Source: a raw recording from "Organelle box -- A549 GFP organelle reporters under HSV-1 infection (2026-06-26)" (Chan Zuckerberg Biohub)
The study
A live-imaging collection of A549 human lung adenocarcinoma cells, each well carrying one GFP-tagged organelle marker, left uninfected or infected with mCherry-tagged herpes simplex virus 1 at MOI 3. It allows organelles and cell state to be compared with and without infection.

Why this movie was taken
It is one of nine uninfected control fields for the H2BC21 marker; 32 infected fields share the marker. Nobody chose it for what it shows. Four panels show one field: top left, GFP-H2BC21 (chromatin), a maximum projection that may not span the cells' whole depth; top right, label-free phase, one plane; bottom left, the virus's mCherry channel, one plane, no virus added here; bottom right, Hoechst (DNA), one plane. Spinning-disk confocal, 0.352 µm per pixel. Seven frames, at 0, 3, 6, 9, 12, 15 and 18 h after virus was added to the infected wells; cells can move, divide or detach unseen between frames. Fluorescence is reduced in size, with fixed contrast and gamma 0.7; the brightest parts can saturate. Bleaching, drift and focus are uncorrected. Fields of one well may overlap.

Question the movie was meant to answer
What do the nuclei, chromatin signal and cells of an uninfected culture do over 18 h, as a baseline for the infected wells?

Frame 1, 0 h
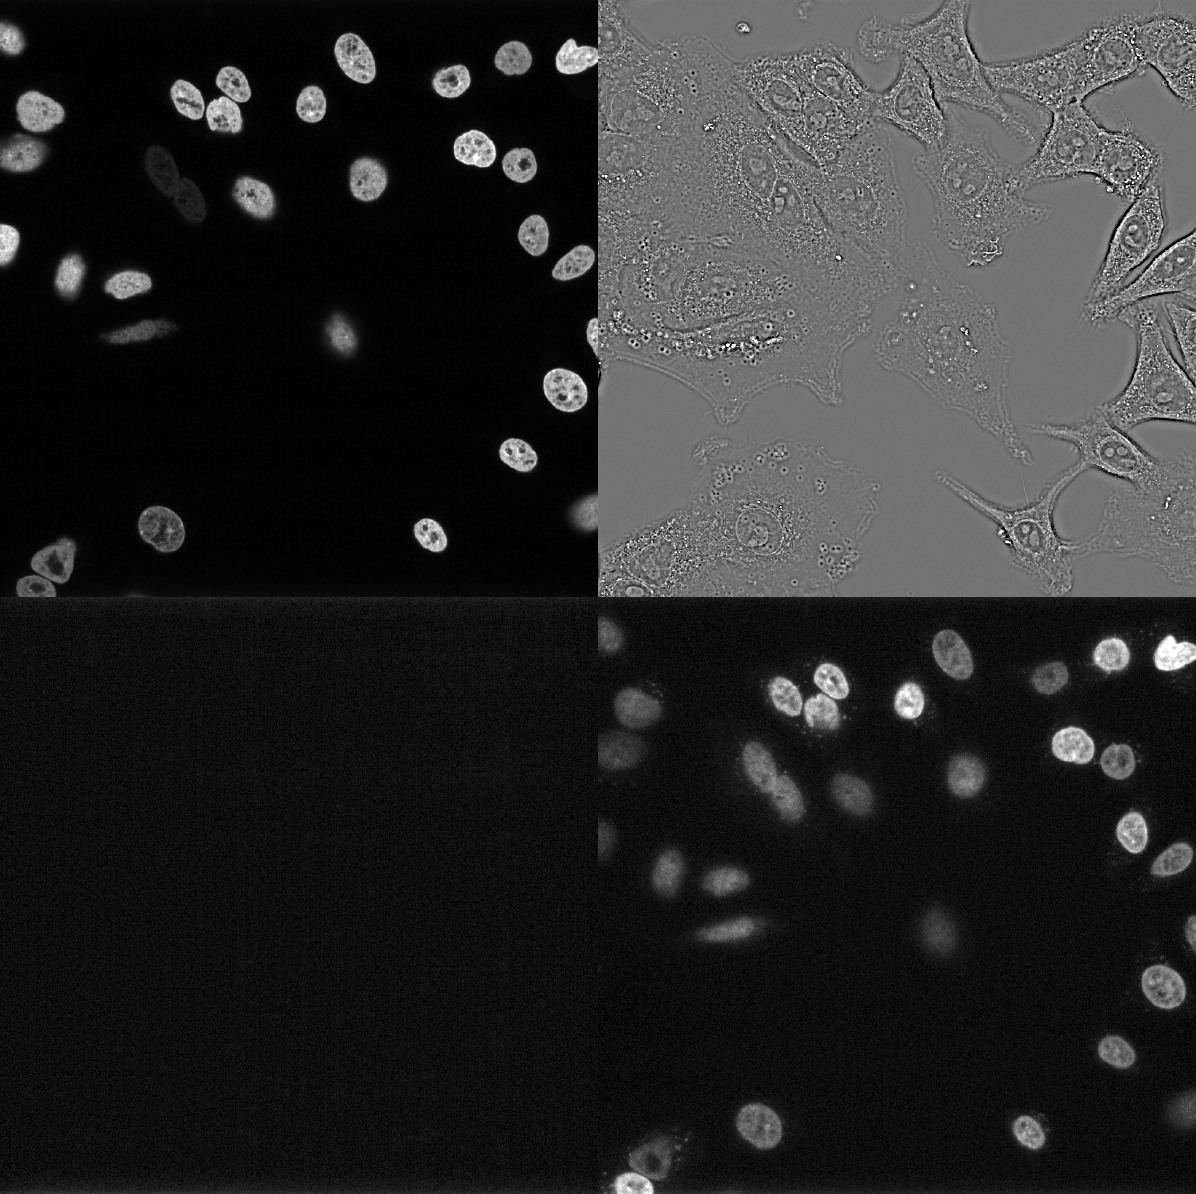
The system is a sparse sheet of A549 lung adenocarcinoma cells whose chromatin carries GFP-tagged H2BC21, a core histone H2B. H2B is built into nucleosomes and exchanges slowly, so GFP reports where chromatin lies and how compact it is, while Hoechst reports DNA independently. HSV-1 replicates in the nucleus, and in other work it pushes host chromatin to the nuclear edge and disrupts nucleoli. This uninfected field shows what nuclei do without it, including ordinary division, migration and death.

At 0 h every clearly visible nucleus is in interphase: outlines are mostly smooth ovals, with no condensed chromosomes or mitotic plates. Chromatin fills the nuclei, excluded mainly from dark holes that match the nucleoli seen in phase. One lower-left nucleus is triangular with a large central void, so odd shapes exist without virus. Two touching nuclei have very little GFP but ordinary Hoechst, so they contain DNA and probably express little tagged histone; they may share one binucleate cell. Cells range from broad, thin, vesicle-rich spreaders to compact, spindly cells linked in chains, with open substrate for migration. Some blurred nuclei probably lie off the focal plane. The mCherry channel shows only background, as expected without virus.

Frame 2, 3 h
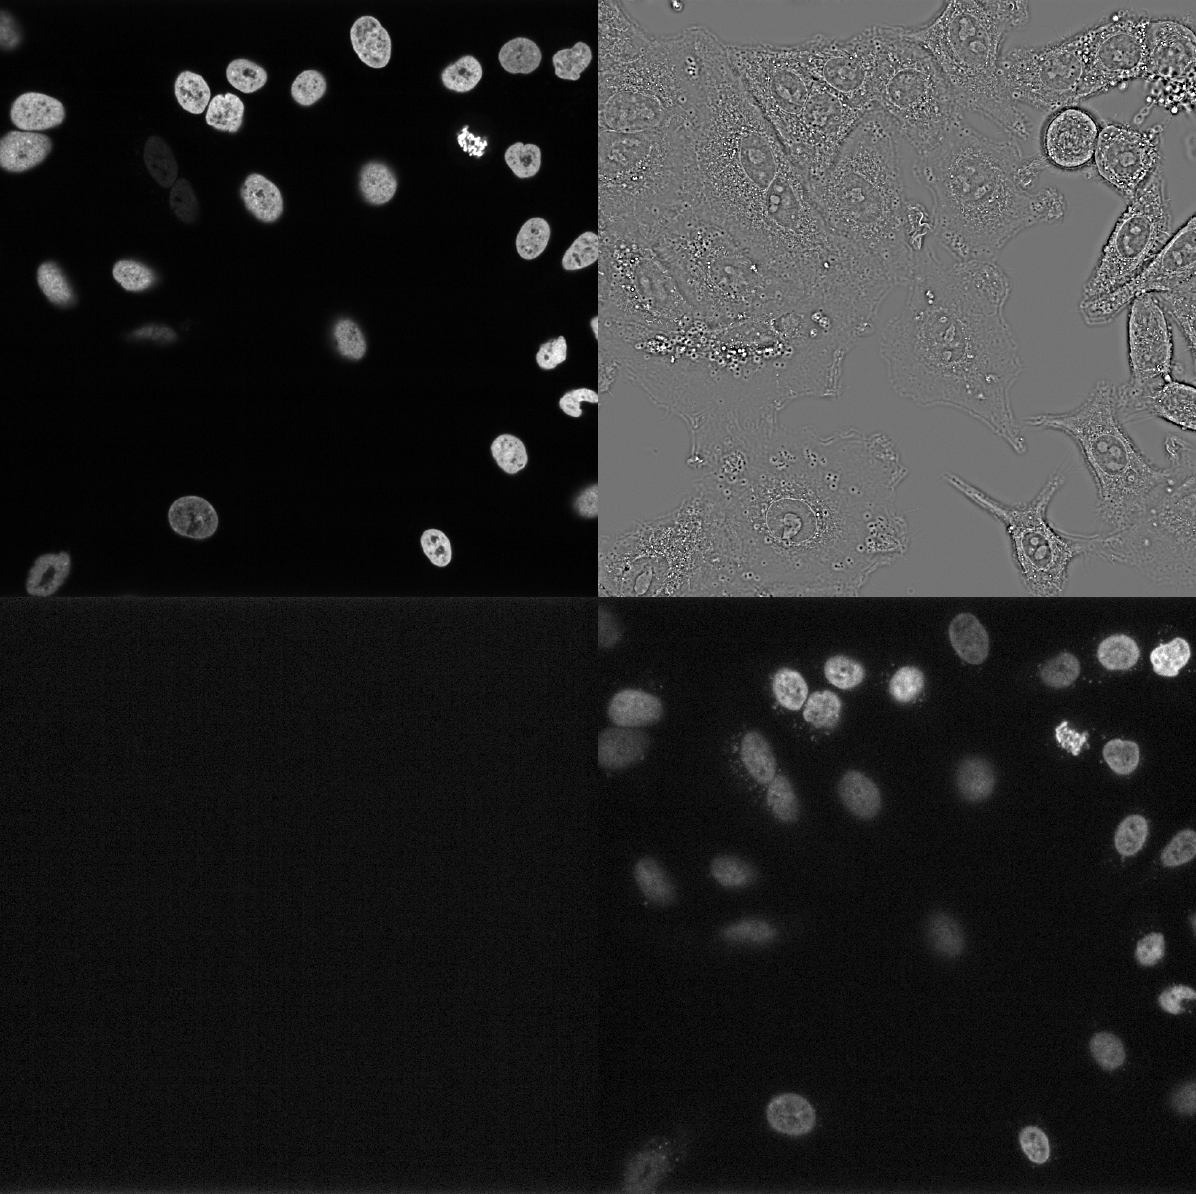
The culture is cycling: one cell has entered mitosis, and another has probably completed it since 0 h. In the upper-right chain, a large interphase nucleus has become a ragged cluster of very bright, separate clumps in both H2BC21 and Hoechst, and its cell has rounded up in phase. The match shows real DNA compaction, as condensed chromosomes pack nucleosomes densely. With no tidy plate, this is probably prometaphase.

Farther down the right side, the large nucleus is gone, and two smaller ones lie where it was, in two smooth, adjoining cells. One is C-shaped, a form common just after telophase, when chromosomes re-form a nucleus around a spindle pole. The division itself fell between frames.

At the upper-right edge, a mass of refractile blebs has appeared beside a cell with an intact nucleus. It resembles remains of a dying cell in phase but shows no DNA in either channel, so it may be debris or a shed fragment, and its origin is unseen.

The triangular nucleus appears to have become oval while keeping its void, so its angular outline was probably a temporary deformation. The two GFP-poor nuclei remain paired and faint, fitting low expression. mCherry stays at background, so compact, bright or indented chromatin here arises without virus.

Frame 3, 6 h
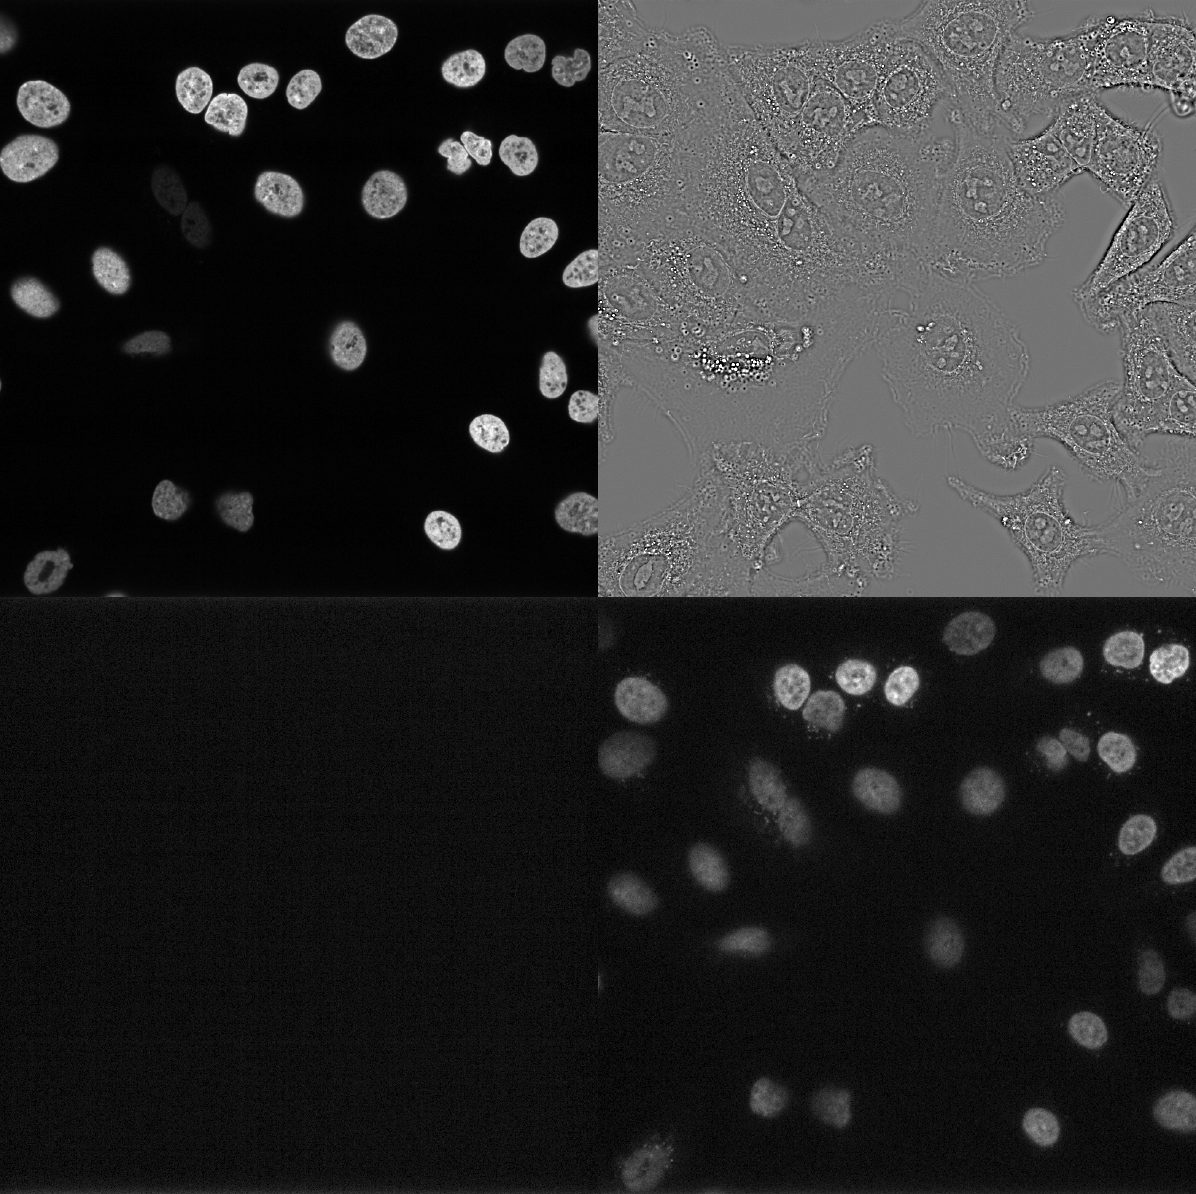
The culture completes two divisions in this interval. The condensed cell in the upper-right chain has become two small, lobed nuclei lying side by side in flattened, adherent cells, so it passed through anaphase and its chromatin decondensed and respread within 3 h. This supports the prometaphase reading and argues against a dying cell. The lobes probably reflect chromosomes not yet fully merged into smooth nuclei.

In the lower left, the broad cell's large, GFP-dim nucleus has been replaced by two smaller nuclei of similarly low GFP. It was still in interphase at 3 h, so all of mitosis fell between frames. Its daughters have already spread and meet at a narrow junction, possibly a remnant of the cytokinetic bridge.

The earlier pair on the right has matured: the C-shaped nucleus is now rounded and its sister a smooth oval, consistent with nuclear re-expansion in G1. The GFP-poor pair and the nucleus with the central void persist, and mCherry stays at background.

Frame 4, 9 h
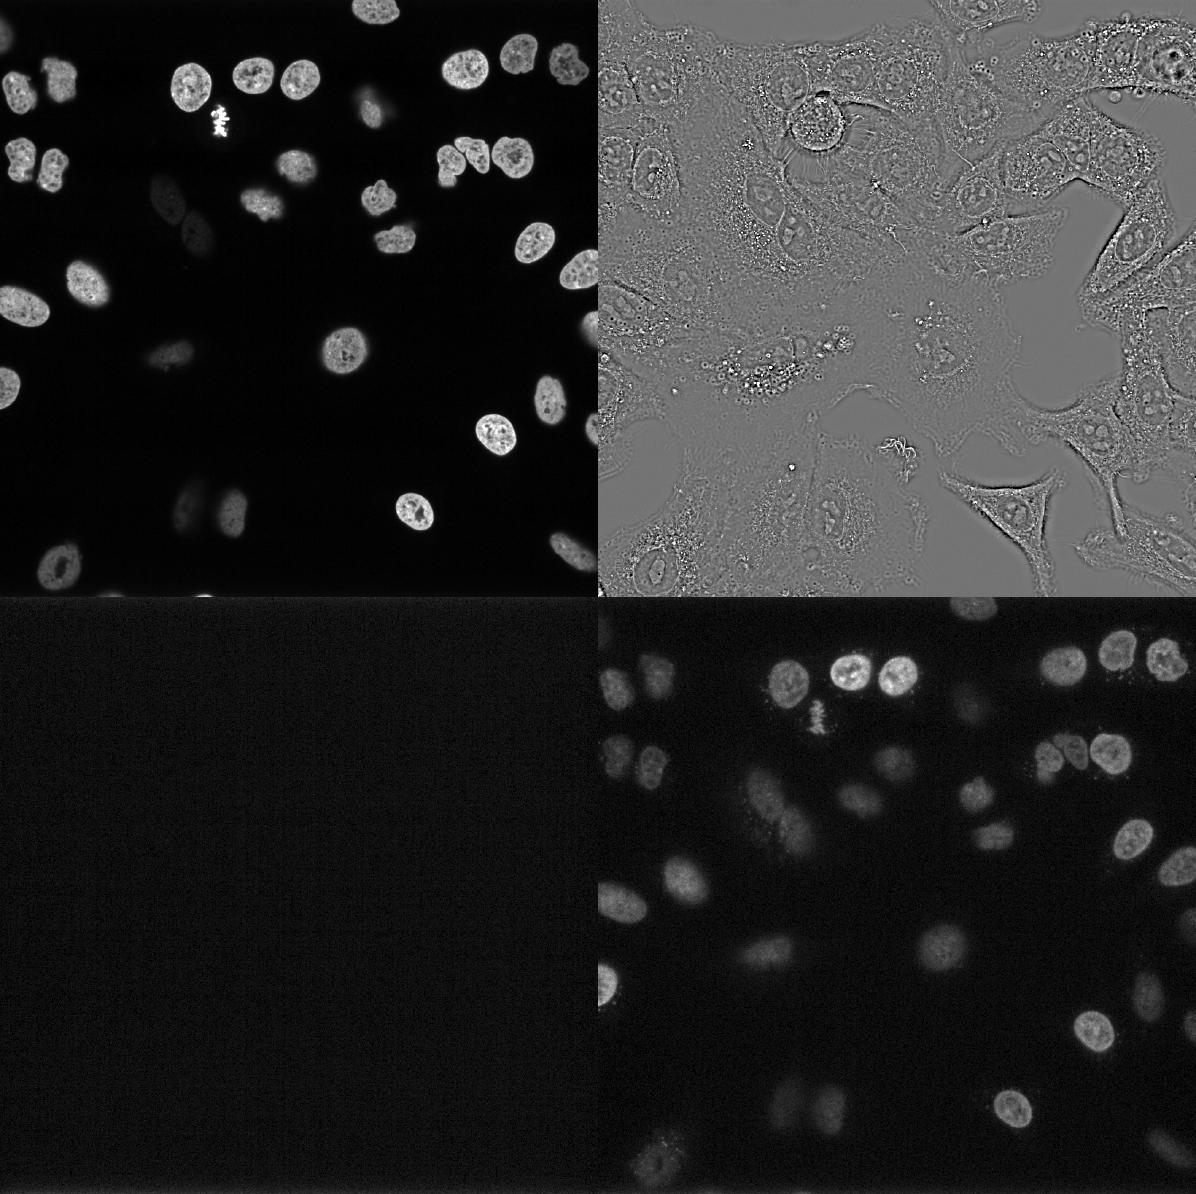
The culture divides more in this interval than in either earlier one. In the upper left of the sheet, one interphase nucleus has been replaced by a narrow, saturated H2BC21 bar that Hoechst matches. Its cell has rounded up, with thin retraction fibres still gripping the substrate. This is probably a metaphase plate seen edge-on, with spindle forces holding the chromosomes at the cell's equator.

Four large nuclei, two at the left edge and two in the broad central cells, have given way to pairs of smaller, lobed nuclei in flattened cells. Each pair's summed H2BC21 roughly equals its parent's, as expected when one chromatin complement is shared between sisters, making four completed divisions likely though mitosis itself was missed. A fifth is probable near the top, where the large nucleus has been replaced by one cut by the field edge and a small, blurred one about 35 µm away, where none lay before. The clustering could be chance or partial synchrony.

The upper-right daughters remain lobed three hours on, so incomplete chromosome merging alone no longer explains their shape well; lasting nuclear deformation is possible. The lower-left daughters have spread widely, and their narrow junction is no longer evident. Dimming of one in both DNA channels probably reflects focus. mCherry stays at background, making lobed nuclei part of the uninfected baseline.

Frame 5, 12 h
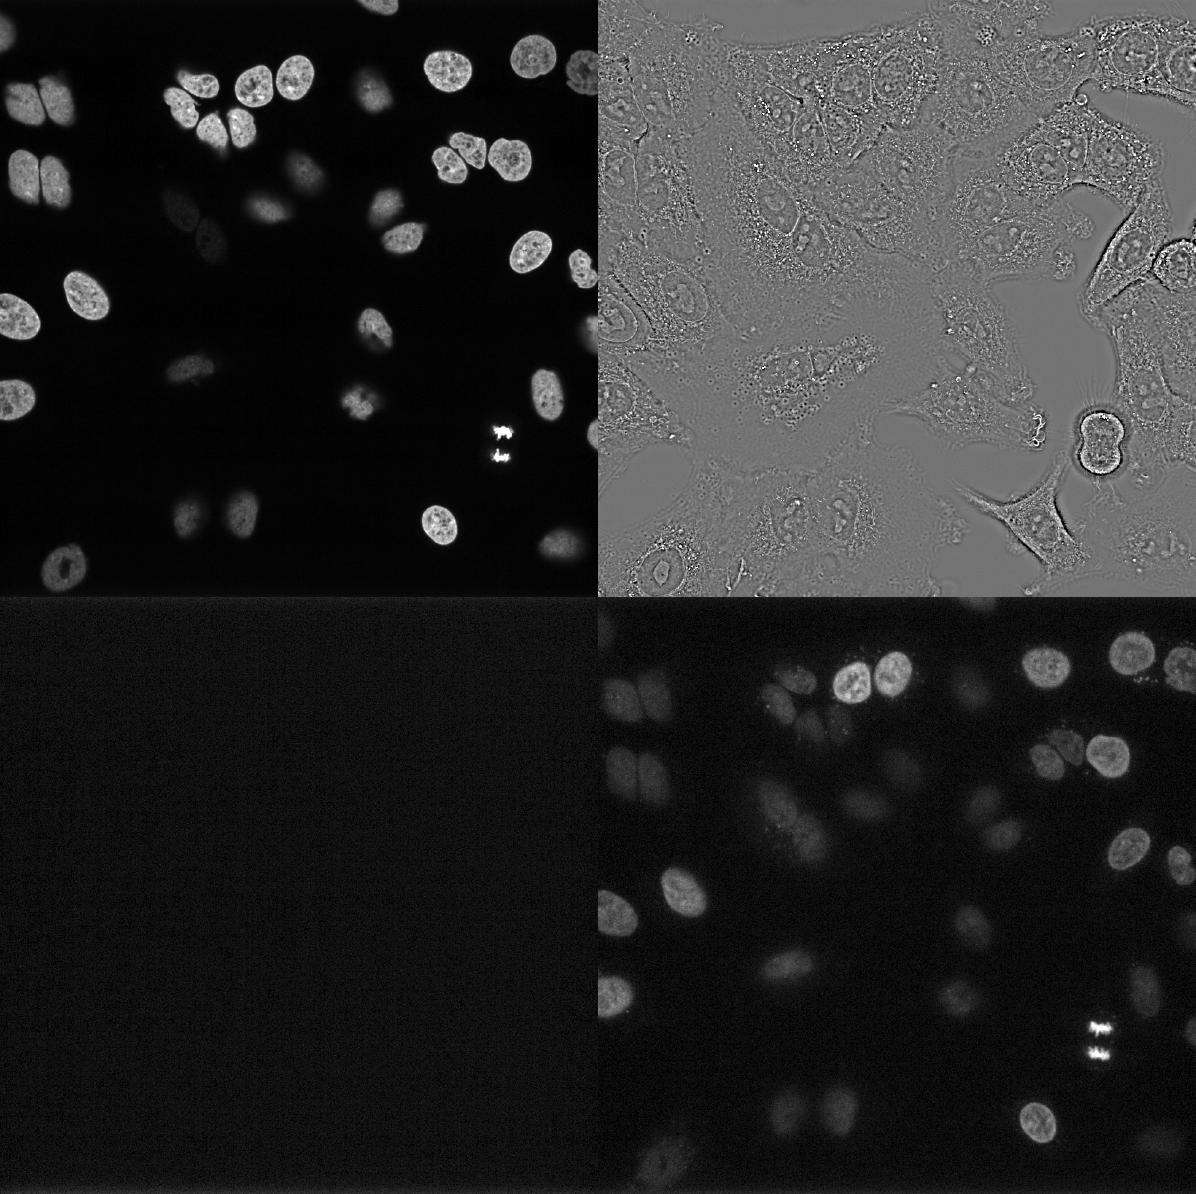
The culture keeps dividing, and one cell is caught splitting. On the right, the bright oval nucleus of 9 h has become two parallel, saturated chromatin bars, matched by Hoechst, in a rounded cell pinched at its waist. The spindle has separated the sister chromatids, and an actomyosin ring is probably cutting the cell between them: late anaphase or early telophase.

The upper-left metaphase cell and its interphase neighbour have been replaced by four small nuclei, so the plate most likely resolved normally and the neighbour divided unseen. The large central nucleus has likewise given way to two irregular nuclei in separate, spreading cells. At the right edge, a small lobed nucleus in a rounded cell may be another new daughter.

The left-edge and central daughters have become smoother, supporting lobing as an early-G1 shape that fades with nuclear expansion. Even one upper-right daughter is now rounder, while its sister remains indented, so the lasting deformation proposed at 9 h is less general. mCherry stays at background.

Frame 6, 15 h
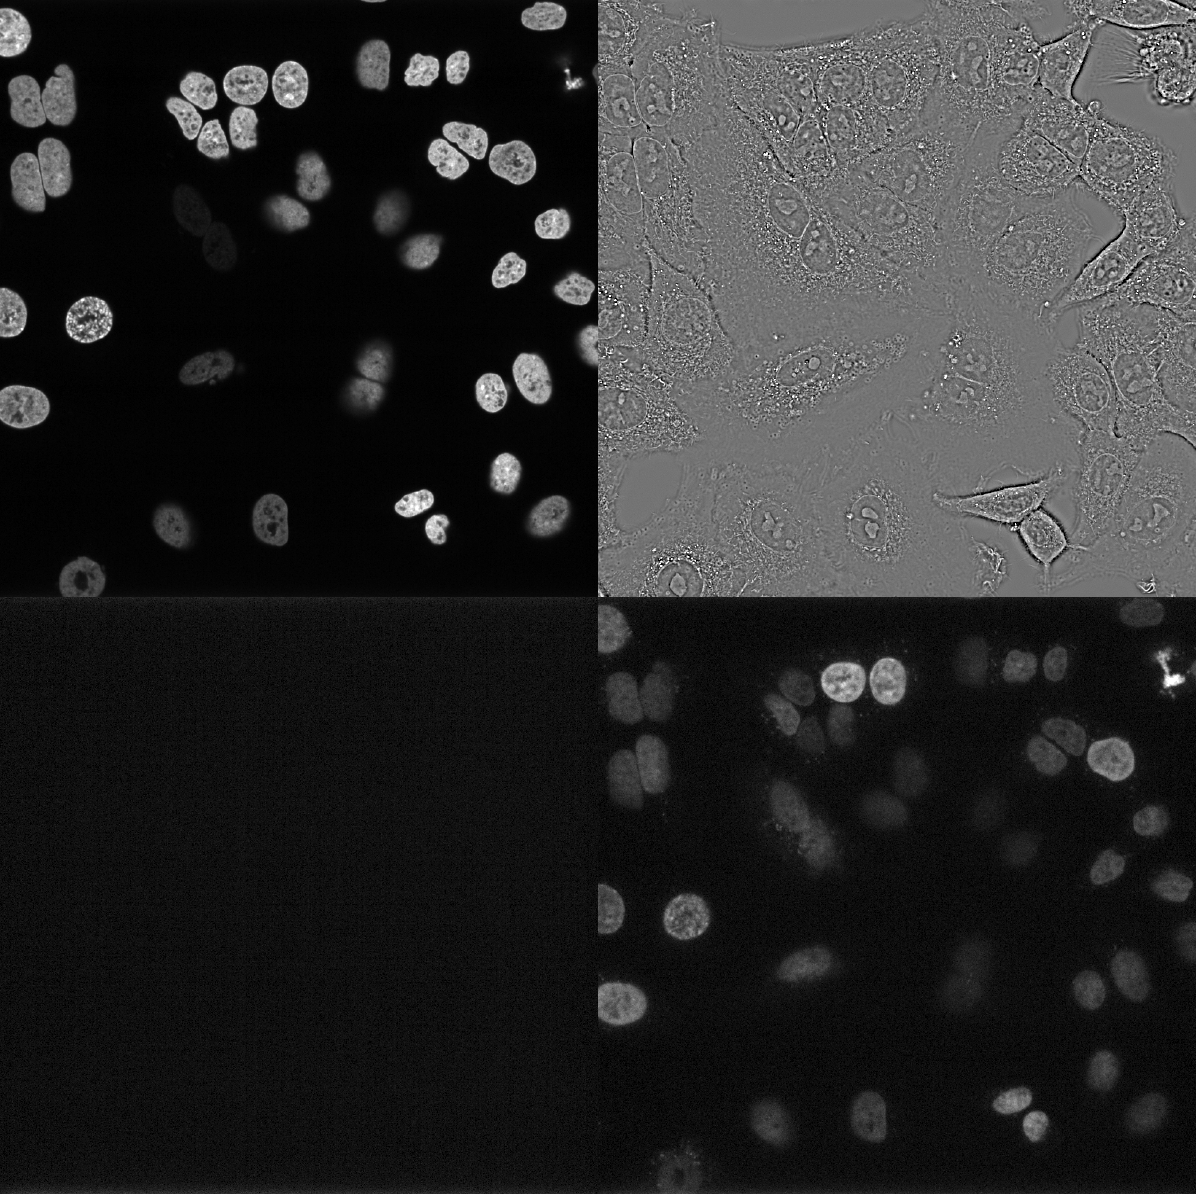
The culture keeps cycling, and its right side carries most of the division. The 12 h anaphase cell has finished: two oval nuclei with decondensed chromatin now lie well apart in flattened cells, so chromatin reopening and respreading took under 3 h. Three other nuclei, one near the top, one in the right-hand chain and one in the spindly lower cell, have probably given way to smaller pairs. The lower pair is bright, one member notched, fitting early G1.

At the left, a smooth oval nucleus has become round and densely speckled in H2BC21, with matching Hoechst texture, while its cell stays flat. This is probably prophase, chromosomes condensing before rounding.

At the upper right, a rounded, blebbing cell with retraction fibres is pinched into two lobes. Condensed DNA lies in both, one mass compact and the other more blurred, with a strand joining them across the waist. This is probably anaphase or telophase with a chromatin bridge, in which unseparated chromatids are stretched between the poles; a tilted, disordered mitosis or a dying cell remains possible.

The central daughters' nuclei now abut, so their separation at 12 h may not have been permanent. mCherry stays at background.

